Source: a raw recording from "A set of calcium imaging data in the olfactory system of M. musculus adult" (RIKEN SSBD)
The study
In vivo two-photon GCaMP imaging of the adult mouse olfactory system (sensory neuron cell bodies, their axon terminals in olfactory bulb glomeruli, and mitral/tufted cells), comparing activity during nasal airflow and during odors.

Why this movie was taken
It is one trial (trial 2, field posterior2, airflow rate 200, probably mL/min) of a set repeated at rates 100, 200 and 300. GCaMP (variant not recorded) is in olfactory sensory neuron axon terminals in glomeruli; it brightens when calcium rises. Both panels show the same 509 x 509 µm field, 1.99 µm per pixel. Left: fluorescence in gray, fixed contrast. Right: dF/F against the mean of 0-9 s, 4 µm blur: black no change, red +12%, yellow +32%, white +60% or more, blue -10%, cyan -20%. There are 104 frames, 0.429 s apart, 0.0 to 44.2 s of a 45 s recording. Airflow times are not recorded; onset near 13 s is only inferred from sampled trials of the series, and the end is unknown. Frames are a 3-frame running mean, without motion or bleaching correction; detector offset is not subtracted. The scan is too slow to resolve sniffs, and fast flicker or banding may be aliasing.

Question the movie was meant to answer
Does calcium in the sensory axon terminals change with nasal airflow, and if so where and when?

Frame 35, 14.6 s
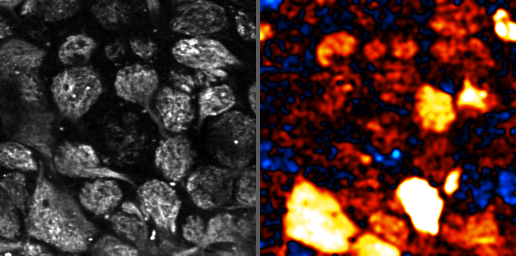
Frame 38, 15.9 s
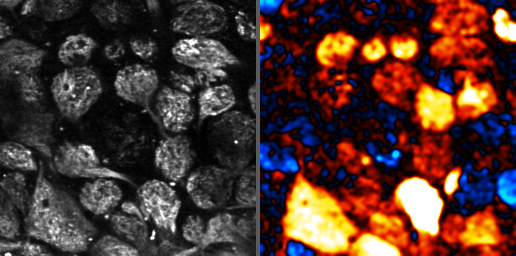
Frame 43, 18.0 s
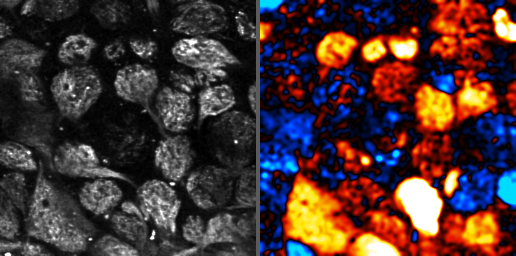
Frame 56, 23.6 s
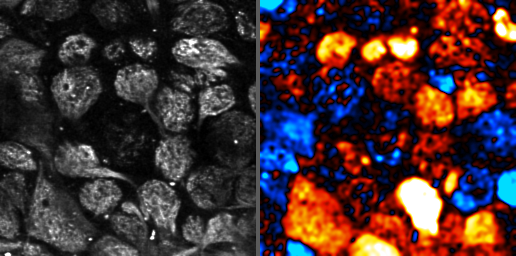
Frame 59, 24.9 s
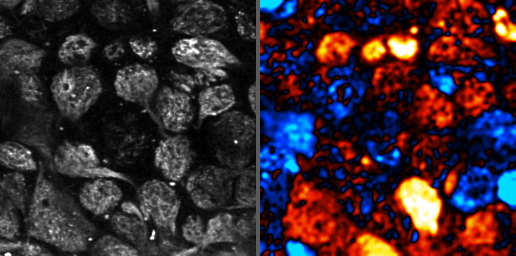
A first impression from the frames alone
Fine structures in the dark gap switch up and down together with the stimulus. The notes do not describe this. One compact spot brightens while a short chain of two spots joined by an arc darkens beside it. Both are clear by 14.6 s, hold their places through 24.9 s, and have largely gone by 27.5 s. The up and down spots are roughly 25 to 30 µm apart, far more than the sub-micrometre sideways shift, so this is not the close-set pair that one slightly displaced object would give. Possible causes are single axon fascicles of different receptor types with opposite responses, or a small vessel changing calibre. A reversible local focus change while flow is on is also possible. Against a purely neural reading, the most negative spot also dips at 11.2 s and reappears low at about 30.5 and 37.8 s, so it may be sensitive to position.

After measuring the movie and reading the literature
Airflow dims one bulb strand, brightens its neighbour
At the edge of one dim smell-processing ball (glomerulus) in a live mouse's brain, part of a thin beaded strand loses roughly a third to a half of its fluorescence when the rest of the field responds to nasal airflow, while a nearby spot brightens by half or more, in all seven trials examined.

Tests that could not be run come first: there is no zero-flow movie, no calcium-insensitive channel, no vessel or receptor label, and only one field. Cause is therefore inferred.

In the olfactory bulb each glomerulus gathers sensory axons sharing one receptor. Around the lower rim of one very dim glomerulus run thin beaded bright strands, visible in the raw fluorescence. While the field responds to airflow, one spot there brightens and a nearby arc darkens, as the first reader said.

The boldest claim I keep is small: in 7 of 7 trials the up-spot rises (+50 to +163%) and the D3 part of the arc falls (-34 to -57%), each beyond 3 baseline s.d.. Five were movies I opened, one the main movie, one a folder identified only by elimination. The other two dimming spots keep their sign in 7 of 7, but pass 3 s.d. in only 5 (D2) and 4 (D1). Of 473 pooled punctum positions, the only seven that fall more than 30% in every trial are at D2 or D3.

Movement is the serious rival. There is a stimulus-locked shift of about 0.15 pixel, and a proxy for focal plane moves slightly in several trials. I first called this noise; the split-baseline test shows it is not only that. The change it predicts at the spots is never beyond -11% and sometimes of the wrong sign. The D3 bead is dim in one group of focal planes and bright in the other, yet falls in both. Purely local axial motion remains possible. D2 dips with the whole field at 11.2 s and is partly position-sensitive. D1 ends high in one trial and low in another, and a control punctum rose 26% in one trial.

Could processing have made it? The three-frame mean blurs timing by about half a second but cannot create opposite changes lasting ten seconds. The spots' baselines lie well inside the gray range. The color panel's 4 µm blur and division by a dim baseline exaggerate spot size and percentage, so I used the gray panel. Detector offset is unknown, so percentages are approximate.

The best reading, about 80% for U and D3, is opposite calcium changes in neighbouring strands. That they are sensory axons of different receptors, and whether suppression starts in the nose or the bulb, is untested. One-fibre continuity and faster timing than suppressed glomeruli are not claimed.

The nearest paper I opened, PMC6265328, shows mixed sensory axons giving odor microdomains within mouse glomeruli. What remains new is opposite-sign change in thin strands during plain airflow. The likely source paper could not be read, so this is a new case of a known kind.

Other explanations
(1) Reproducible focus or tissue movement: about 12% as main cause of U and D3, more for D1 and D2. For: stimulus-locked shift; D2's dip with the field; a plane proxy that moves 0.3-0.4 of the small baseline difference between trials at nearly the same depth. I first took that as noise bias, but splitting the baseline leaves 0.29-0.38 in several trials, so a small real focal or common activity change remains. Against: the change it predicts at the spots is never beyond -11% (main D2), and up to +15% in the wrong direction (200_1 D2); movement towards the other plane family is at most 5% of that difference. The proxy is linear and comes from tissue outside the spot region, so purely local axial motion is not excluded. (2) Vessel calibre change: about 2%; bright beaded lines change while surrounds are flat; no vessel label. (3) Spill from strong responders: below 2% as cause of the decreases. (4) If neural, presynaptic inhibition in the bulb instead of suppression in the nose: about 25%, cannot be separated. (5) The strand is not a sensory axon: about 10%, no label.

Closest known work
PMC6265328 (passages opened), the nearest: single mouse glomeruli with microdomains of different odor tuning from co-innervating sensory axons; 4.8% of active glomeruli in OMP+/- and 24.7% in OMP-/-. Same: mixed axons in one glomerular territory. Left as new: opposite-sign change in thin strands during plain airflow. PMC8270923 (opened): different presynaptic patterns inside Xenopus glomeruli; other species, odor, sensitivity differences. PMC7335155 (opened): mouse sensory axon and cell-body GCaMP; mixture suppression, notes inhibitory responses easier to detect in glomeruli; whole glomeruli and odors. PMC5676773 (abstract only): odor-evoked inhibition in fly sensory neurons. Not readable: Xu 2020, PMC7443284; Inagaki 2020 known only as a citation.

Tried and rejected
Shift, blur and plane-proxy explanations: too small. My earlier dismissal of the within-family proxy values as noise bias: withdrawn after the split-baseline test. Strand faster than suppressed glomeruli: withdrawn as a claim. Half-change was 13.7-15.4 s against mostly 15.4-17.6 s, but two glomerular estimates fall at 12.4 and 14.2 s, an early brightening may mask the glomerular drop, and a 3-frame mean blurs onsets. Half-recovery of the D spots ran 21.4-27.5 s, not one fixed time. Flow-rate grading: none clear; only one trial at 100. D1-D2-D3 as one fibre: not established. Bad controls: (167,203) and (145,132) behave as responders, and (150,27) drifts differently between trials.

